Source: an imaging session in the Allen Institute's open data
# Visual cortex cells that are busiest when the screen is blank

Drifting stripes are the standard way to excite primary visual cortex. In this mouse they mostly switched off the cells recorded in layer 2/3. Two thirds of the active excitatory cells fired on a blank screen and lost most of that activity when a grating appeared. The population as a whole lost about three quarters of its activity, and none of 100 different gratings raised it above the blank-screen level.

The silence had structure. It was stronger at the shallower of two depths. Each patch of cortex was silenced from its own part of the visual field, so many cells had a receptive field that was a hole in their ongoing activity. When the cells resumed firing, they still carried information about the grating that had just gone. A smaller, mostly deeper group of cells responded in the textbook way.

## The circuit and the experiment

Layer 2/3 of primary visual cortex receives visual input largely from layer 4, combines it with signals from neighbouring cortex and higher areas, and sends the result onward. Its excitatory pyramidal cells also recruit inhibitory interneurons, so a stimulus can either raise or lower a given cell's firing. Cells that are suppressed by every high-contrast pattern have long been known, but they typically make up 1–5% of visual neurons. In an earlier Allen Institute study, such suppression was common in one class of interneuron, the VIP cells, and rare in excitatory cells, including those marked by the gene Cux2 (Millman and colleagues, eLife, 2020).

Cux2 cells are the ones recorded here. They expressed the calcium indicator GCaMP6f in a 106-day-old female mouse, which was awake, head-fixed on a wheel and had no task. A two-photon microscope imaged four sites in primary visual cortex, each 400 µm across, about 9.5 times a second. Each site had an upper plane, 130–140 µm deep, and a deeper plane at about 240 µm. Of 290 cells, 172 produced at least 20 clear calcium transients and are called active. "Activity" below means firing inferred from the calcium signal, which can appear about a tenth of a second early.

For ten minutes, small grating patches appeared back to back, for a quarter of a second each, at 81 positions. Then came 56 minutes of large gratings at 80% contrast, combining four orientations, five stripe widths and five temporal frequencies. Each of the 1,500 presentations lasted one second and was followed by a 1.25-second gap. The session ended with a minute without stimuli. The screen is assumed to have been plain grey whenever no stimulus was listed.

## 1. Gratings silence most of the active cells

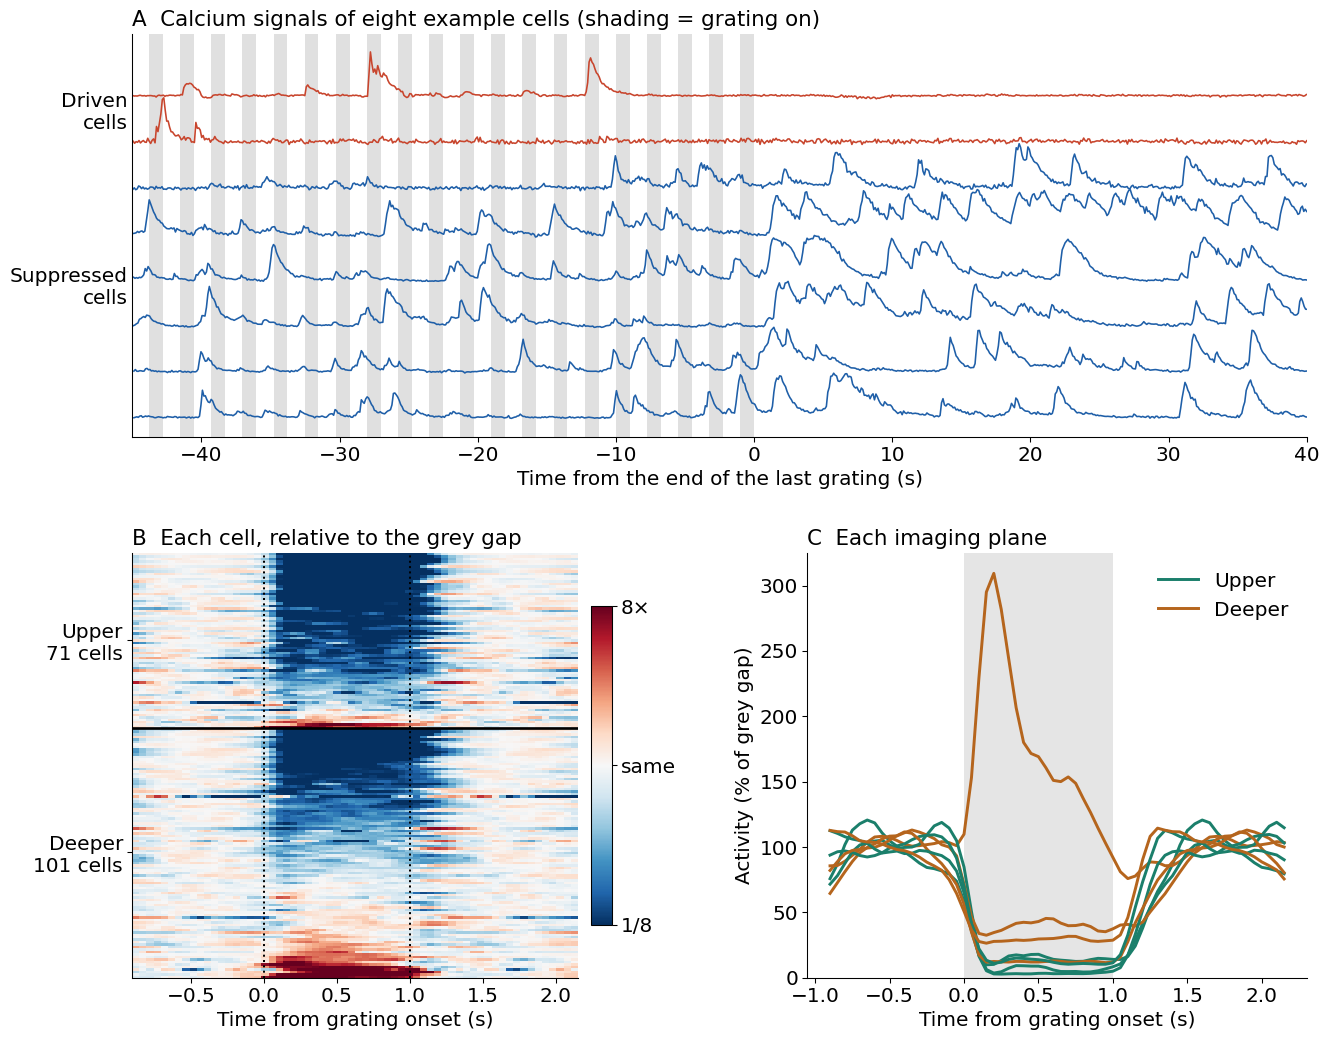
Gratings reliably lowered the activity of 113 of the 172 active cells (66%) and raised the average activity of only 16 (9%). The 113 suppressed cells together fell to 9% of their level in the grey gaps, and the typical one to 14%. Their large calcium transients, on average 6.4 per cell per minute of gap, dropped to 0.5 per minute of grating. The fall was complete within about 0.15 seconds of onset and lasted as long as the grating did.

Summed over all active cells, activity during gratings was 23% of that in the gaps. Even the most favourable grating left it at 49%. The 20 busiest cells supplied nearly 60% of the gap activity, but without them gratings still halved the total. Many of the quiet cells dimmed too, but on average no more than the tissue around them, so their own suppression is uncertain. Counting only cells that dimmed more than their surroundings, about 40% of all cells were suppressed.

A clock error that swapped gratings and gaps would produce just such a result. However, the silence lasted one second, matching the grating and not the longer gap. Cells that were excited gave their selective responses in that same second. Nor was the fall created by correcting for background glow, because uncorrected fluorescence dropped in all 113 cells, about three times as much, proportionally, as in the surrounding tissue. Suppression was equally deep when both the wheel and the mouse's eye were still.

The likeliest cause is that a large, high-contrast pattern recruits more inhibition than excitation in these cells. In other work, somatostatin interneurons respond strongly to such patterns, while layer 2/3 pyramidal cells as a population respond better to low contrast than to high (Millman and colleagues). Calcium signals cannot distinguish added inhibition from withdrawn excitation, so this remains an inference.

## 2. The balance shifts within 100 µm of depth

In the upper planes, 61 of 71 active cells (86%) were suppressed, and gratings cut total activity to 8% of the gap level. In the deeper planes, 52 of 101 (51%) were suppressed and 43% of the activity remained. More activity survived in the deeper plane at all four sites.

Excitation ran the other way. Thirty-seven active cells were reliably excited by their own best grating, judged on trials not used to choose it. Thirty-one of them lay in the deeper planes. Among all 290 cells the imbalance was milder, 40 deeper against 17 upper. The excited cells were very selective: typically only 3 of the 100 gratings evoked more than half of the peak response.

Seven of the 37 were suppressed by gratings on average despite having a favourite. The other 30 are called driven cells below, although suppressed and driven cells lay along a continuum and need not be distinct types. The driven cells alone were enough to identify a grating's orientation on 63% of single trials, against 25% by chance. This cortex therefore represented the stimulus well, using few cells.

Depth was not the whole story. One deeper plane reversed the general pattern, rising to 177% of its gap activity during gratings, with two cells supplying about half of that activity. Only 2 of its 23 active cells were suppressed, compared with 16 of 20 in the plane directly above. The other three deeper planes together kept only 26% of their activity.

The proportion of grating-responsive cells is known to nearly double between upper layer 2 and layer 4 (O'Herron and colleagues, eNeuro, 2020). This session suggests that some superficial cells which fail to respond positively are in fact strongly affected by the stimulus. A plausible explanation is that deeper cells receive enough excitation from layer 4 to overcome an inhibition that reaches both depths.

## 3. Suppressed cells have receptive fields of silence

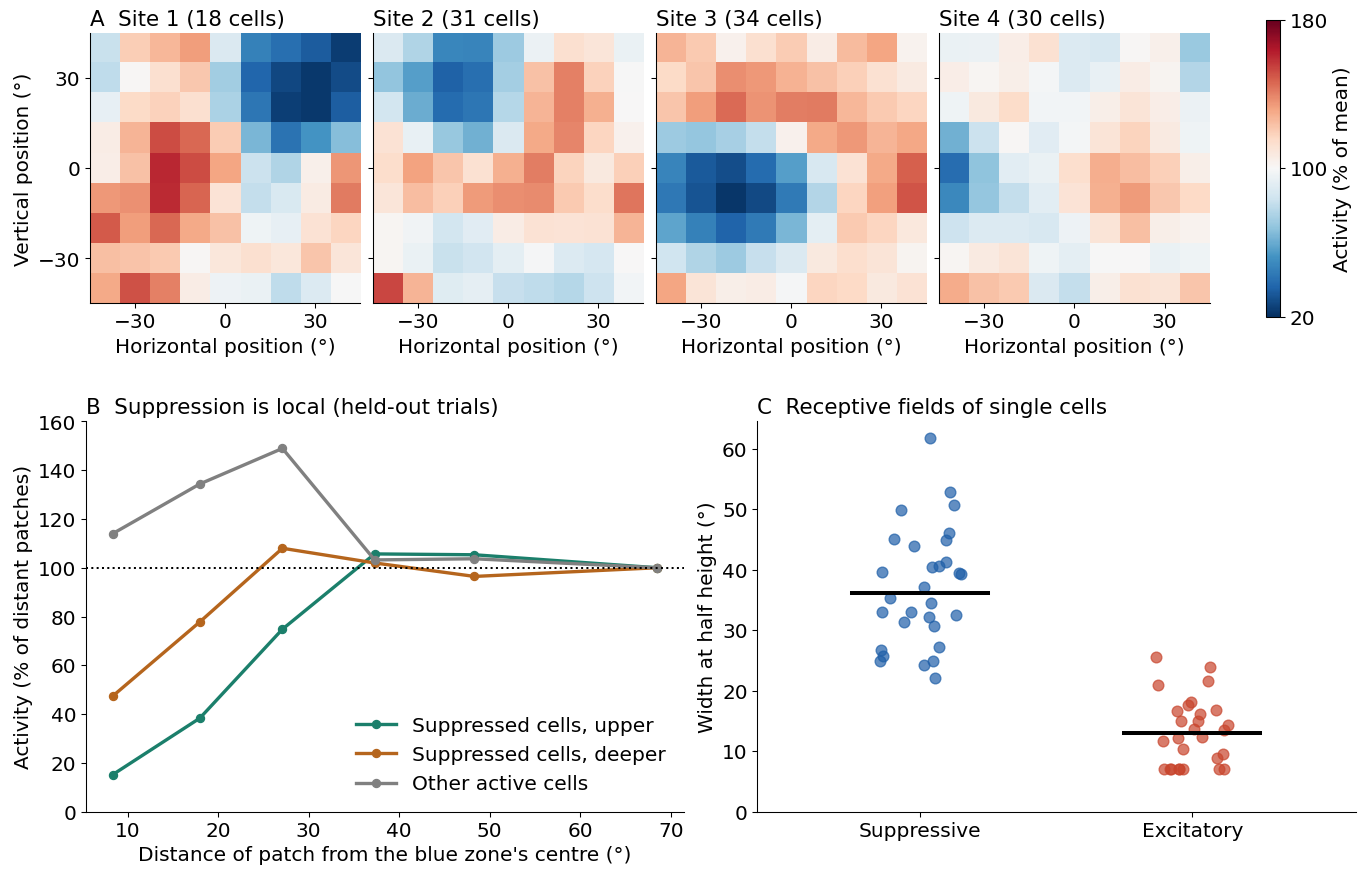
If gratings merely changed the animal's overall state, their position on the screen should matter little. Instead, the suppressed cells at each site were silenced from one region of visual space, shown in blue above. This region moved from site to site, as expected from the cortical map of the visual field, although the regions of two sites overlapped. It was faintest at the fourth site, where it lay at the edge of the mapped area.

A patch within 15° of the region's centre reduced activity to 32% of the level seen with distant patches, on trials not used to locate the centre. Compared with the moment just before the patch, activity fell to 45%. Depth mattered again: relative to distant patches, upper cells fell to 19% and deeper cells to 50%. The effect had vanished by 30–40° from the centre. A screen-filling pattern was therefore unnecessary, since a quarter of a second of local pattern removed most of the activity.

In 30 or so active cells, the clearest feature of the individual map was a suppressive field. Nearly all of these cells were also suppressed by the large gratings. Their fields had a median width of 36° at half height and typically lay within 10° of their site's common centre. Almost as many cells had mainly excitatory fields, with a median width of only 13°, close to the resolution of the map. The difference may be exaggerated, because the floor at zero firing broadens a dip while the firing threshold sharpens a peak.

About half of the excitatory fields belonged to suppressed cells, and they lay a median of 34° from the centre of the site's suppressive region. Some cells were thus excited by a pattern beside the place that silenced their neighbours. The population did not have a general excitatory ring, however. Patches 30–50° from the centre left its activity at 102% of the level seen with distant ones, although one site rose by about a quarter.

Wide fields shared among neighbours are what one would expect from interneurons that pool the output of many nearby cells and inhibit them in return. As a guess, the displaced excitatory fields reflect horizontal or feedback connections, whose effect can emerge only where this local inhibition is weak.

## 4. The same cells stay active when stimulation stops

Firing in the gaps could have been a brief rebound from each grating. The final minute shows that it was largely a sustained state. Without any stimulus, the suppressed cells ran at 123% of their level in the gaps of the preceding 11 minutes, about 15 times their level during gratings. They were still at 114% in the second half of that minute. They were also active in the ten blank seconds before the first large grating, at nearly six times the level that the early gratings would allow, though at less than half their final level.

These cells produced 92% of the active population's output in the final minute, against 36% during gratings. A cell's activity in the gaps predicted its activity in that minute well, with a rank correlation of 0.77. Its activity during gratings predicted nothing (0.02). Spontaneous and grating-evoked activity were largely the work of different cells.

The suppressed cells did not fire as one mass. With stimulus, pupil and movement accounted for, pairs in the same plane had an average correlation of 0.05 across gaps, and pairs at different sites 0.02. These weak partnerships were nonetheless consistent. The pattern of pairwise correlations in the gaps resembled that during patch mapping (correlation 0.48) and that in the final minute (0.30, against less than 0.04 for shuffled timing). Stable connections or shared inputs probably organise this activity, which each grating interrupts. Whether it needs a lit screen is unknown, because darkness was not tested.

## 5. Returning activity carries a trace of the last grating

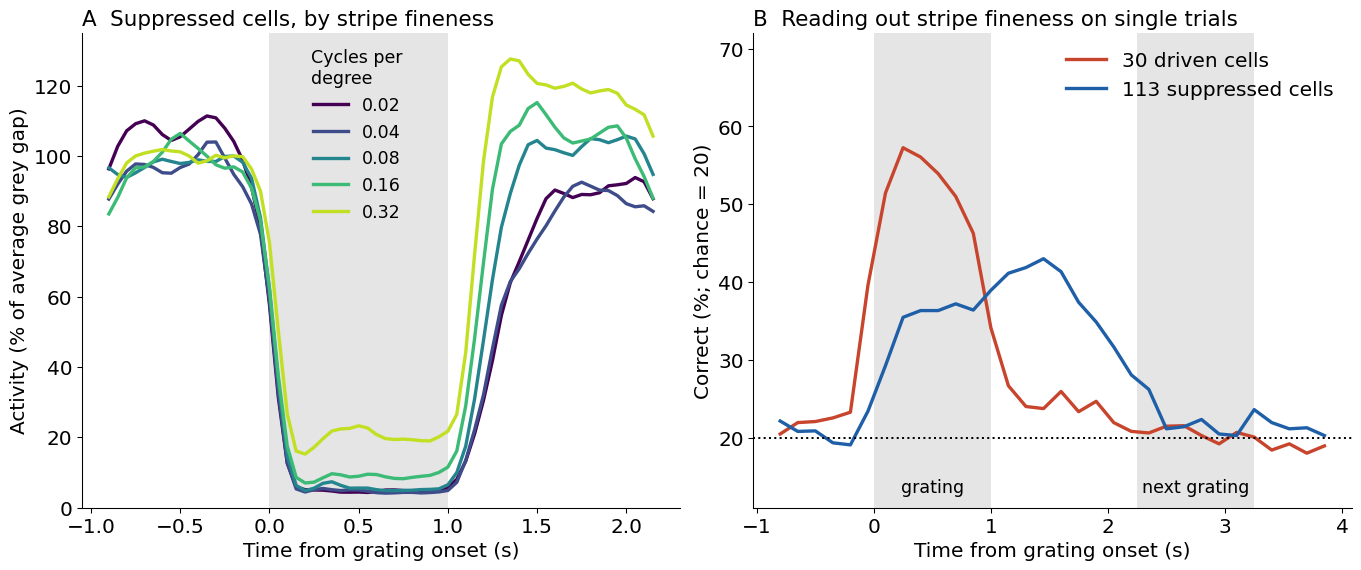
Coarse stripes suppressed most completely. Gratings of 0.02–0.08 cycles per degree left 5% of the gap activity, whereas the finest, at 0.32, left 20%. The pupil had the opposite preference. It narrowed by about 8% for the two finest gratings and by less than 1% for the coarsest, so pupil constriction cannot explain the silence.

Coarse stripes also had a longer aftermath. The cells regained half their usual activity about 0.30 seconds after the coarsest grating ended, compared with 0.13 seconds after the finest. They then reached about 85% of the average gap level after the two coarsest gratings and 119% after the finest. This is further evidence against a simple rebound, in which deeper suppression should be followed by stronger firing.

Gap activity depended on the previous grating's stripe width in 67 of the 113 cells, on its temporal frequency in 63, and on its orientation in only 8. From the activity of the suppressed cells in a single gap, the previous stripe width could be identified 44% of the time, against 20% by chance. That was as good as from the same cells over the whole grating (45%). The driven cells, by contrast, dropped from about 65% over the whole grating to 27% afterwards. The figure reads out briefer moments, so its values during the grating are lower.

Lingering calcium and pupil changes explain little of this trace, because accuracy remained near 40% after allowing for pupil size and each cell's activity during the grating. By the following gap the information was essentially gone (22%). The two groups therefore reported the stimulus over different periods, the driven cells while it was present and the suppressed cells for about a second longer. Slowly fading inhibition, or adaptation in inputs selective for stripe width, could leave such a trace. Nothing here shows that the mouse used it.

## 6. Movement raises activity without lifting the suppression

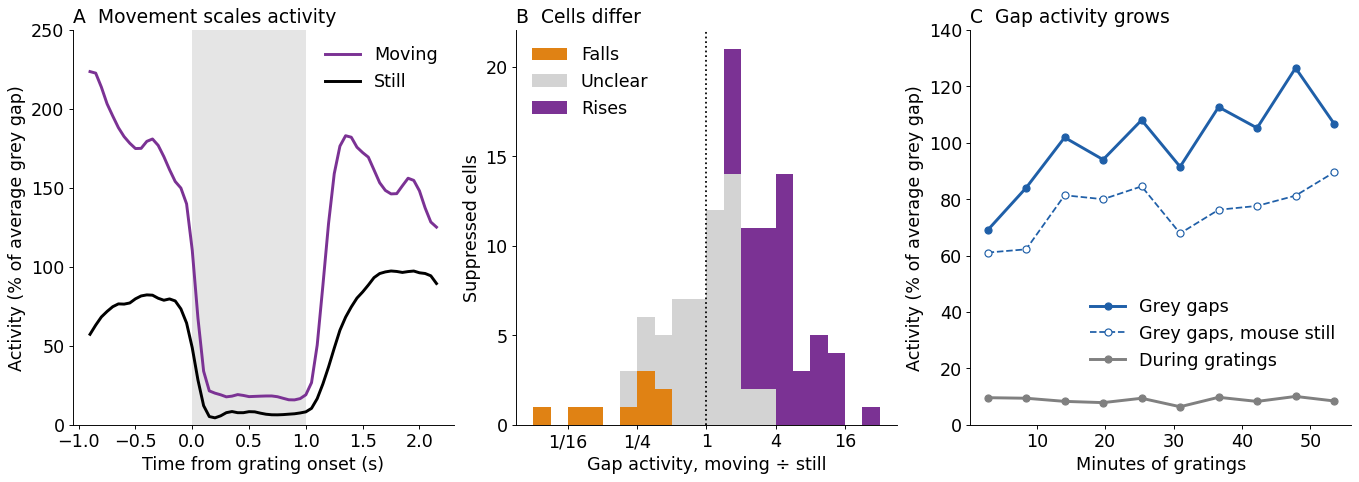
This mouse almost never ran, sustaining more than 3 cm/s for only 16 seconds in the whole session. It did shuffle and rock the wheel, and its pupil was then 36% wider than at rest. Comparing 181 such trials with 587 still ones therefore measures movement and arousal together, and says little about sustained running.

With movement, the summed gap activity of the suppressed cells rose about 2.4-fold, and that of the typical cell 1.7-fold. Gratings nevertheless cut activity by almost the same proportion in both states, to 9.6% of the gap level during movement and 9.0% at rest. Arousal and visual suppression behaved like two separate multiplying factors.

Individual cells differed widely. Fifty-two suppressed cells became reliably more active with movement, by a median factor of 4.2, while about ten fell to a median of 29% of their resting level. Each cell tended to keep its relationship to movement from the first half of the gratings to the second (correlation across cells, 0.83). Among the 30 driven cells, movement strengthened grating responses in about half, and their gap activity also rose, about 1.7-fold.

Movement thus amplified both groups, during gratings and between them. The suppressed cells gained about ten times more activity in the gaps than during gratings, which simple displacement of the brain would not readily produce. One established proposal is that arousal activates VIP interneurons, which restrain somatostatin cells and so release pyramidal cells. Because high-contrast gratings suppress many VIP cells, that circuit could account for both the blank-screen activity and its collapse. It would need something more to explain why movement still amplified responses during gratings.

## 7. Blank-screen activity grows, mostly early in the hour

Nearly an hour of repeated stimulation did not wear the suppression down. Between the first and last 11 minutes of gratings, the suppressed cells' activity during gratings barely changed. Their activity in the gaps rose by 52%, with most of the climb in the first quarter of an hour. It increased in 84 of the 113 cells and in all eight planes, though barely in one.

The mouse moved more often late in the session, but the rise was 40% on trials when it was still, and about 35% allowing for both movement and pupil size. The focal planes drifted by 3–11 µm, which could alter single cells. However, the difference between gap and grating also grew in the diffuse glow of every plane, which should depend little on focus. The driven cells showed no consistent change, which leaves open a slow gain increase affecting both groups.

Adaptation over seconds was modest. The typical driven cell responded 10–25% less late in a grating than early in it, and repeating an orientation or stripe width on consecutive trials had no detectable effect. Suppression did not fade within a grating at all, leaving 9% of gap activity early and 8% late.

One guess is that cells silenced for nearly half of every minute become more excitable in compensation. Without a comparable hour of blank screen, this cannot be separated from an effect of time alone.

## What this session adds

In this animal, the presence of a pattern governed which excitatory cells were active. A uniform region of the screen allowed a large group, dominant in the upper planes, to fire at a level set partly by arousal. A high-contrast grating in that region silenced them, while large gratings engaged a few selective, mostly deeper cells. An area reading from the first group could in principle learn where the scene is empty and something of what was recently there.

The 66% should not be taken as the proportion for layer 2/3 in general. Only about 36 cells were detected per plane, a small share of the neurons present, and cells that fire often on a blank screen are both easier to find and easier to show as suppressed. Some mouse lines carrying this indicator, occasionally including this one, also develop epileptiform activity (Steinmetz and colleagues, eNeuro, 2017), although the session's quality checks found none and the cells were only weakly synchronised. Why suppression dominated here, when it was rare in earlier recordings of the same cell class, is unresolved. The tests that would help most are other mice, lower contrasts, darkness and recordings from the interneurons themselves.

